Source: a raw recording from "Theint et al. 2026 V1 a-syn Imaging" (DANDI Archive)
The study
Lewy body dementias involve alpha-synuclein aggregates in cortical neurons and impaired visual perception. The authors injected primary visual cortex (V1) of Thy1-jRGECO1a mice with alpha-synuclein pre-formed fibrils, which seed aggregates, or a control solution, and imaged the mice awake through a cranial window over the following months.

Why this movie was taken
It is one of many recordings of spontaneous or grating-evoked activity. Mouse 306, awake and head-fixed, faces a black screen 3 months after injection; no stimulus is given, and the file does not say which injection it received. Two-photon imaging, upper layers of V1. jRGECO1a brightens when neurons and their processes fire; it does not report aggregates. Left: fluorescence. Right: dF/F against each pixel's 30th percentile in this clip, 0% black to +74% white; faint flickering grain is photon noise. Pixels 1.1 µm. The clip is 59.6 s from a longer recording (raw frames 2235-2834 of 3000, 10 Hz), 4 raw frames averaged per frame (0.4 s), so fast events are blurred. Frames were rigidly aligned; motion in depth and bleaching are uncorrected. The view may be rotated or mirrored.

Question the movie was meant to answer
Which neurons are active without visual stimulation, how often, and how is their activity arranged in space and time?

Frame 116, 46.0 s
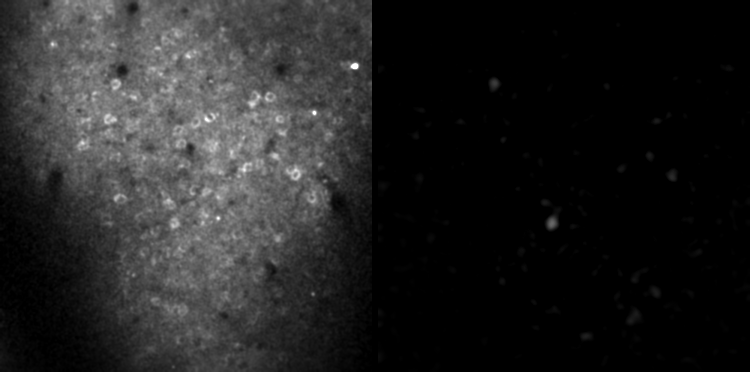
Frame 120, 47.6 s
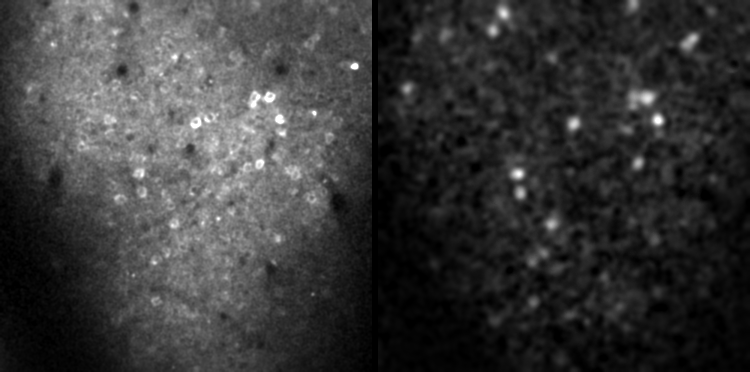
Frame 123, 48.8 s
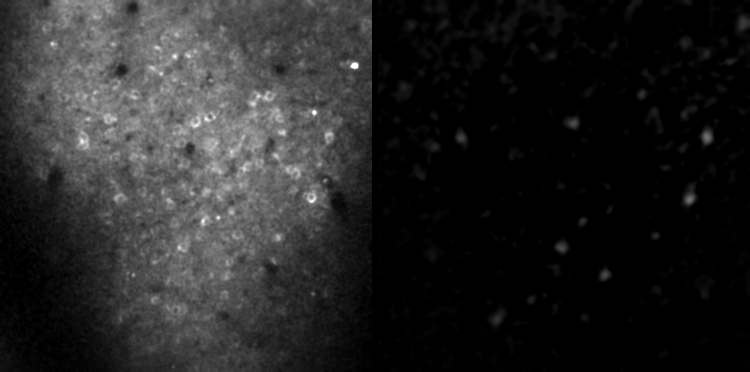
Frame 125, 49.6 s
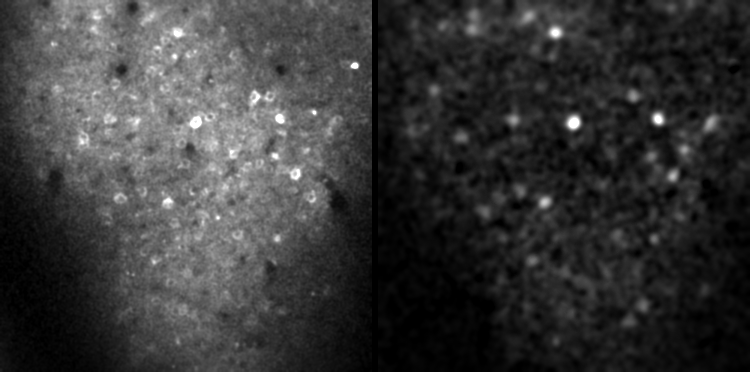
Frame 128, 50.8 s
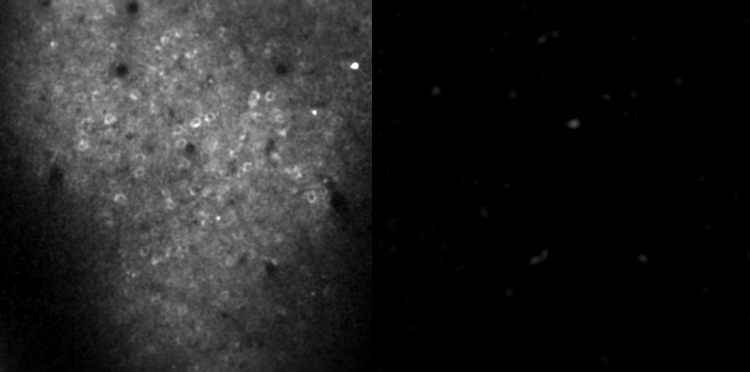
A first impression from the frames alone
A late run of abrupt network-wide falls below baseline in a short period. Nearly all signal drops at or below baseline at 46.0, 48.8, 50.8, 52.4 and 55.6 s, mostly within one 0.4 s frame, while resting rings and vessels stay in place. Earlier in the clip such falls are sparser (18.8, 39.6 s). The sensor decays fast enough to follow a sudden lapse in firing, so brief down-state-like lapses of shared drive in an awake cortex are plausible. Crowding of the falls at 1.6-3.2 s intervals suggests the brain state changed late in the clip, perhaps toward quiet wakefulness or drowsiness. That is inference because behaviour is not shown. The drops were noted before as probably ordinary V1 dynamics; the possible change of state is what deserves a second look.

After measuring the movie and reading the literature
Shared activity dips in resting visual cortex
The late field-wide dimmings are, taken together, real brief lulls in shared brain activity rather than a laser or camera fault; similar lulls occur in all five other movies, and although shared activity swings more widely late in this clip than in its middle, a change of brain state is not shown.

First, what could not be tested: no behaviour, LFP, raw 10 Hz frames or full recording is available, so the suggested change of brain state has no direct test here.

The dimmings themselves are real. Neuropil fluorescence falls at five of five named times, by over 7% within one 0.4 s frame; four reach about -9 to -10%, while 48.8 s reaches only -4%. The dip is nearly the same fraction everywhere, as a laser dip would be. Against that, six still, unsaturated bodies change by -0.5 ± 2.1% over seven late dip frames while the tissue around them falls 9.6%, and the same bodies recover an imposed 10% gain loss as -9.1 ± 1.2%. This holds for the dips pooled; for a single dip the error is too large. Saturated spots scatter from -8 to +8% and were not used. Sideways movement and sharpness do not worsen in dips. Active cells track the neuropil (r=0.78): 12.9 per high frame, 2.1 per dip, never all silent across dips. Shared drive as the cause is inferred.

Are the dips special to the end? Partly. Five of eleven blackouts come earlier, and the deepest trough follows the burst at 17 s. Yet four of the six falls below -9% lie in the last 14 s. Crowding is mostly not significant: p=0.085 and 0.11 for blackouts, and 0.049 to 0.29 across eight stricter variants, with only the fixed baseline at -9% near 0.05. Few events mean little power.

Fluctuation size is the firmer evidence. Once the opening 21 s are left out, shared activity swings more widely late than in the middle in twelve of twelve scan variants. With the burst included, the early part is the most variable. So activity is not stationary, but the late stretch is not unique. Levels form one distribution and show no significant rhythm, which speaks against distinct down states without excluding a milder shift in arousal.

Similar fast falls occur in five of five other movies; significant crowding in none, a change in fluctuation size in one. The blank right panel is partly a display effect, and the clip is a fifth of the recording, so the bunching may reflect where it was cut.

Coherent, state-dependent neuropil fluctuation in mouse V1 is published, as are large slow fluctuations in quiet wakefulness. The source paper could not be opened. My verdict: ordinary ongoing activity (75%), a real state change possible (18%), low interest.

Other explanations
1. Real change of arousal or state late in the clip (quiet wakefulness, drowsiness): for, the late rise in fluctuation size (12 of 12 variants) and 4 of 6 deepest falls in the last 14 s; against, crowding mostly not significant, one-mode levels, no significant rhythm (largest windowed autocorrelation 0.38, p=0.62), and larger variability early with the burst. Behaviour untested. About 18%.
2. Laser or detector gain drop: uniform fractional fall is for it; pooled bodies with passing positive control against. Not excluded for one dip alone. About 2%.
3. Movement: residual lateral shift 0.18 px in dips, 0.21 px in reference frames; template correlation in dips 0.834-0.853, flanks 0.829; bodies do not dim. Depth was not measured directly. About 3%.
4. Blood-volume absorption: should dim the bodies too, and is slow. About 2%.
5. Display clipping alone: explains the black right panel, not the fall in raw fluorescence. Contributes to the look only.

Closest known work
Nearest: PMC5519560 (opened, passages read): two-photon neuropil in mouse V1 L2/3; stimulus-independent modulation coherent over at least 200 µm and state dependent. Same: spatially coherent neuropil fluctuation in V1. Differs: OGB/GCaMP6s, gratings, noise correlations; dips not counted. Left as new: only a description of one clip.
PMC6331430 (opened, passages read): review; large low-frequency fluctuations in quiet wakefulness, smaller when active. Differs: mostly membrane potential in barrel cortex.
PMC9950142 (opened, passages read): neuropil calcium follows LFP and detects up/down states under anaesthesia; authors say the up/down method is not indicated for quiet wakefulness.
PMC8643497 (opened, passages read): striatal fibril seeding, S1, 9 months; more spontaneous activity, synchrony unchanged when stationary and raised with whisking.
PMC4846379, PMC6181368 (opened, passages read): jRGECO1a half-decay 390 ms (AAV), 110-180 ms (Thy1 lines); lysosomal puncta.
PMC12632314 (search opening only): induced ON/OFF periods in awake mice.

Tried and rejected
Could not be run: fall times at 10 Hz, the other 2,400 frames, pupil/running/LFP, direct depth. Repeated frames: none. Vessel lumens and dark corner rejected as inert references: they carry blurred tissue signal; five of six lumens fall 8-11%, one 4%. Rhythm and two-mode tests: not supported. Crowding: not robust. Fluctuation change: supported; a post hoc split at 45 s (p=0.004) was replaced by free-window scans, which still leave out the burst by choice.

Effect of processing: averaging 4 raw frames blurs falls under 0.4 s and can set the apparent one-frame steepness, but cannot create multi-frame troughs. The 30th-percentile baseline makes the right panel look blank; left-panel fluorescence falls independently of it. The excerpt covers 600 of 3000 raw frames, so 'late' means late in the clip and the bunching could be a product of where it was cut. Intensities come from 8-bit frames with one fixed contrast.

